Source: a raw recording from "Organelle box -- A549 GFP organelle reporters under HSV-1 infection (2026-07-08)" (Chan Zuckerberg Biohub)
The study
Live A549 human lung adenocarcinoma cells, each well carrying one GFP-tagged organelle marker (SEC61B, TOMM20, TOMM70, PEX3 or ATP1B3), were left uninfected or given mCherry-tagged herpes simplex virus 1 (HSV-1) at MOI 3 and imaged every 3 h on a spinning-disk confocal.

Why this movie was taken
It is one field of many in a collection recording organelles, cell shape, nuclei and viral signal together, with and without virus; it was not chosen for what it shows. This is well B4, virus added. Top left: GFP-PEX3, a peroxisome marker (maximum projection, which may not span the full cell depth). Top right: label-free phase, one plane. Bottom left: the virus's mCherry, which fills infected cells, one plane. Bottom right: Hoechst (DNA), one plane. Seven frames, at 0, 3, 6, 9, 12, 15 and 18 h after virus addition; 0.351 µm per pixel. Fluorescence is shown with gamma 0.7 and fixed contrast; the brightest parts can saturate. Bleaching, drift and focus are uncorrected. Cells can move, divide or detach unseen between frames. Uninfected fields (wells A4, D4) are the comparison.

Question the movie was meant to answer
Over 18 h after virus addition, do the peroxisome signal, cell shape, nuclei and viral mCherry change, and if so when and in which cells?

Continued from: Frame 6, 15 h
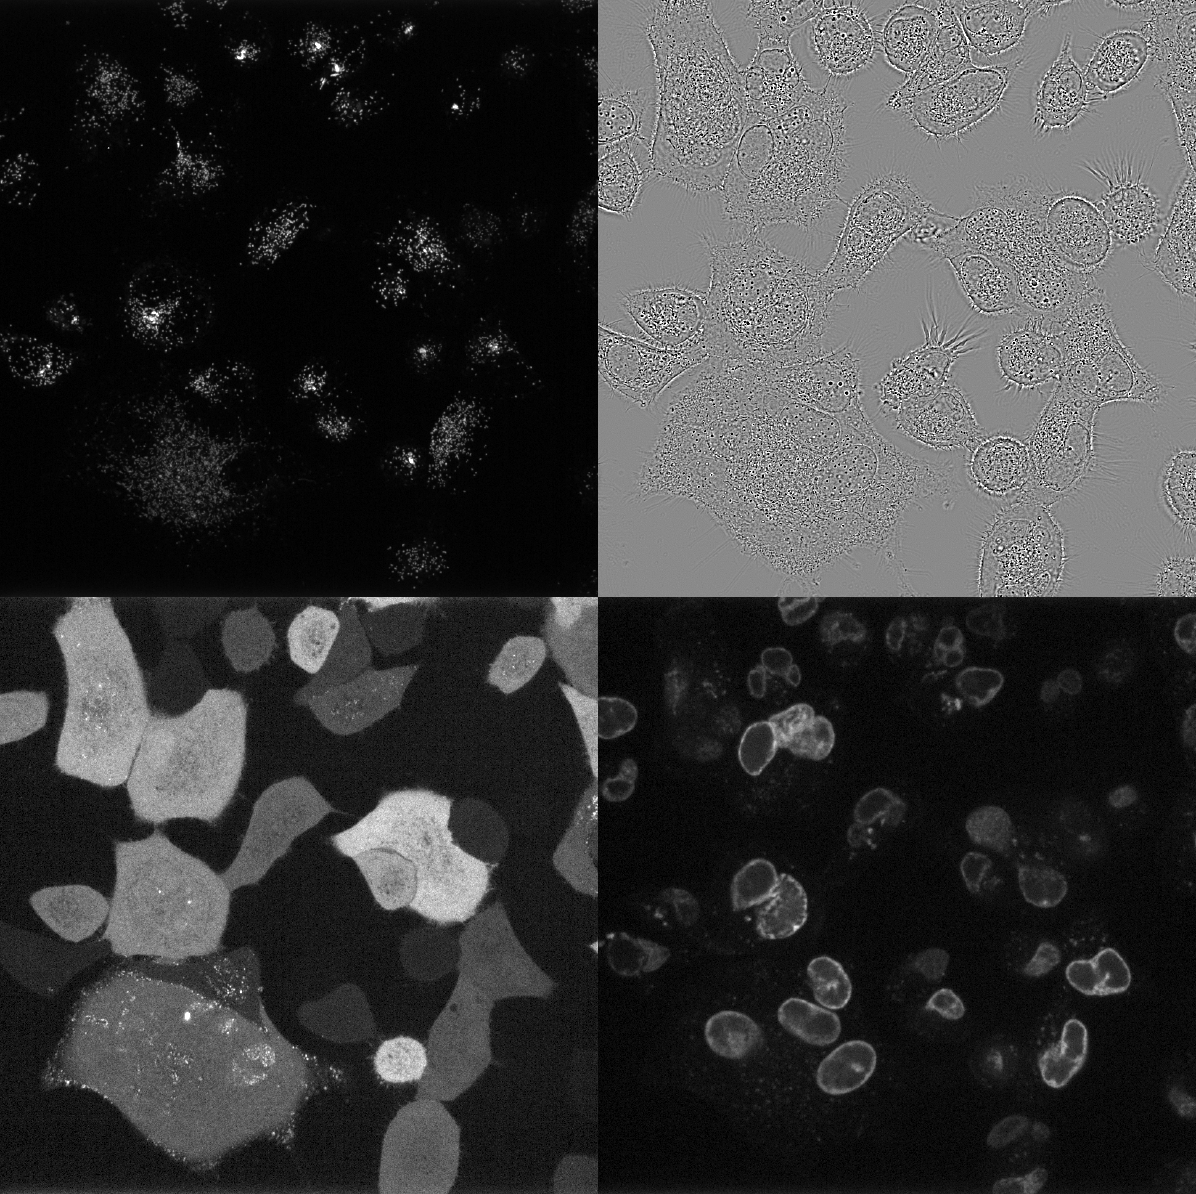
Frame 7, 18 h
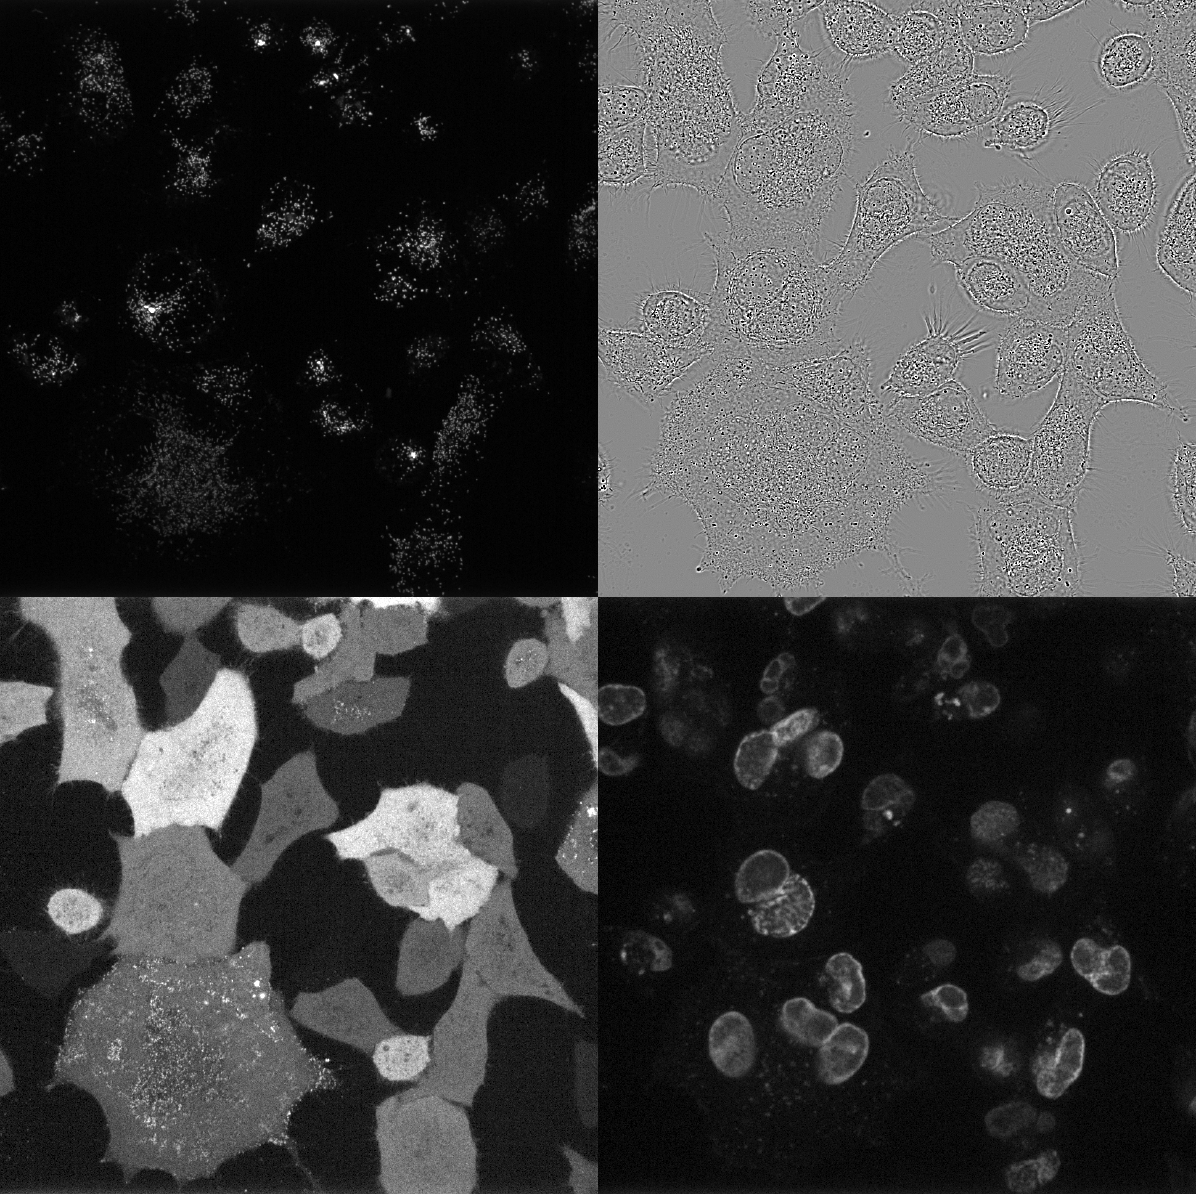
The giant cell may have fused with its neighbour, and perhaps with the cell above. At 15 h sharp borders separated three different mCherry levels; now the neighbour has roughly tripled to match the giant cell with no clear border, its rimmed nucleus sits near the giant cell's three, and the cell above has dimmed slightly while most others brightened, leaving only a shallow step. HSV-1 glycoproteins can fuse infected cells, mixing soluble protein quickly. Against full mixing, the neighbour's peroxisomes still form a looser separate group and puncta stop at the border with the cell above. Independent brightening remains a real alternative, since another faint cell not joined to this group rose about threefold too.

In the giant cell, mCherry puncta have left or faded from one nucleus, still overlie another and now crowd the organelle-rich centre among the peroxisomes. Cytoplasmic envelopment of particles could do this, but focus may contribute.

Expression has risen in most cells, including several barely positive at 15 h, though a few remain faint. Some of these late cells spread out as they brighten, while one small positive cell rounds up, so cell shape does not simply track mCherry. Peroxisomes loosen in several spreading cells, again without clear multiplication, and total GFP-PEX3 stays below half its starting level.

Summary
HSV-1 delivers its DNA to the nucleus, expresses genes in waves, replicates in nuclear compartments, then assembles capsids that leave through the cytoplasm; that sequence is known from other work. Here, mCherry was absent at 0–3 h and barely detectable in two or three A549 cells at 6 h, by which time two cells had probably divided and many had retracted. About eight cells were positive at 9 h, at least a dozen more by 12 h, and nearly all by 15–18 h, at unequal levels. From 9 h, chromatin in many positive cells formed a rim around a darker interior, probably displaced by replication compartments. In the giant multinucleate cell, mCherry puncta lay mainly over the nuclei at 9 h; from 12 h they also filled the cytoplasm and edge while patches remained over some nuclei, and by 18 h they crowded the central organelles. Assembly and export probably overlapped there. Peroxisomes stayed juxtanuclear in many cells, loosened in several spreading ones, and did not clearly multiply, while total GFP-PEX3 signal fell by about half.

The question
The movie and its controls answer most of this. Viral mCherry is clear: at its detection limit in two or three cells at 6 h, present in a minority at 9 h, in about two-thirds of nuclei at 12 h, and in nearly all cells by 15–18 h. Nuclear change is also clear, with chromatin rims first seen at 9 h in the giant cell and others, then in more cells at 15–18 h; uninfected nuclei show none. Cells begin retracting by 6 h and cover falls from about 80% to two-thirds by 9 h, while the uninfected fields checked in A4 and D4 fill in, so retraction goes with virus addition. It does not track mCherry cell by cell: negative cells retract, and some positive cells round while others spread. Peroxisomes loosen in some cells at 15–18 h. Field-wide GFP-PEX3 falls to about half by 12 h here, and also falls in the other infected fields checked (B4, C4), but holds or rises in the uninfected ones, so bleaching alone does not explain it. Rounding out of the imaged depth may contribute; in the flat giant cell, total signal stayed level from 6 h while single puncta dimmed.

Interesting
1. The giant cell makes abundant mCherry puncta despite modest diffuse signal, several brighter cells have few, and its neighbour shows puncta over its nucleus at 12 h before appreciable diffuse mCherry. Puncta may mark capsids or virions, so reporter level may not measure assembly. The pattern is clear; their identity is uncertain, and tagged capsid protein can also aggregate in nuclei (PMC3432071). Capsid staining, electron microscopy and imaging every few minutes would test it.

2. The giant cell and its neighbour lose their mCherry border between 15 and 18 h, and the step to the cell above nearly vanishes as that cell dims, while peroxisome groups remain distinct. This could be glycoprotein-driven fusion with slow organelle mixing. Confidence is low to moderate, because independent brightening could match the levels. A membrane marker, photobleaching across the old border, or a gB-deficient virus would test it.

3. The cell above the giant one appears to hold two nuclei in one cytoplasm, one with a smooth chromatin rim and one with coarse clumps (9–18 h). Each nucleus may progress separately, depending on the genomes it received. Confidence is low to moderate, since one plane may cut them differently. Three-dimensional imaging with ICP8 staining and viral DNA labelling would test it.

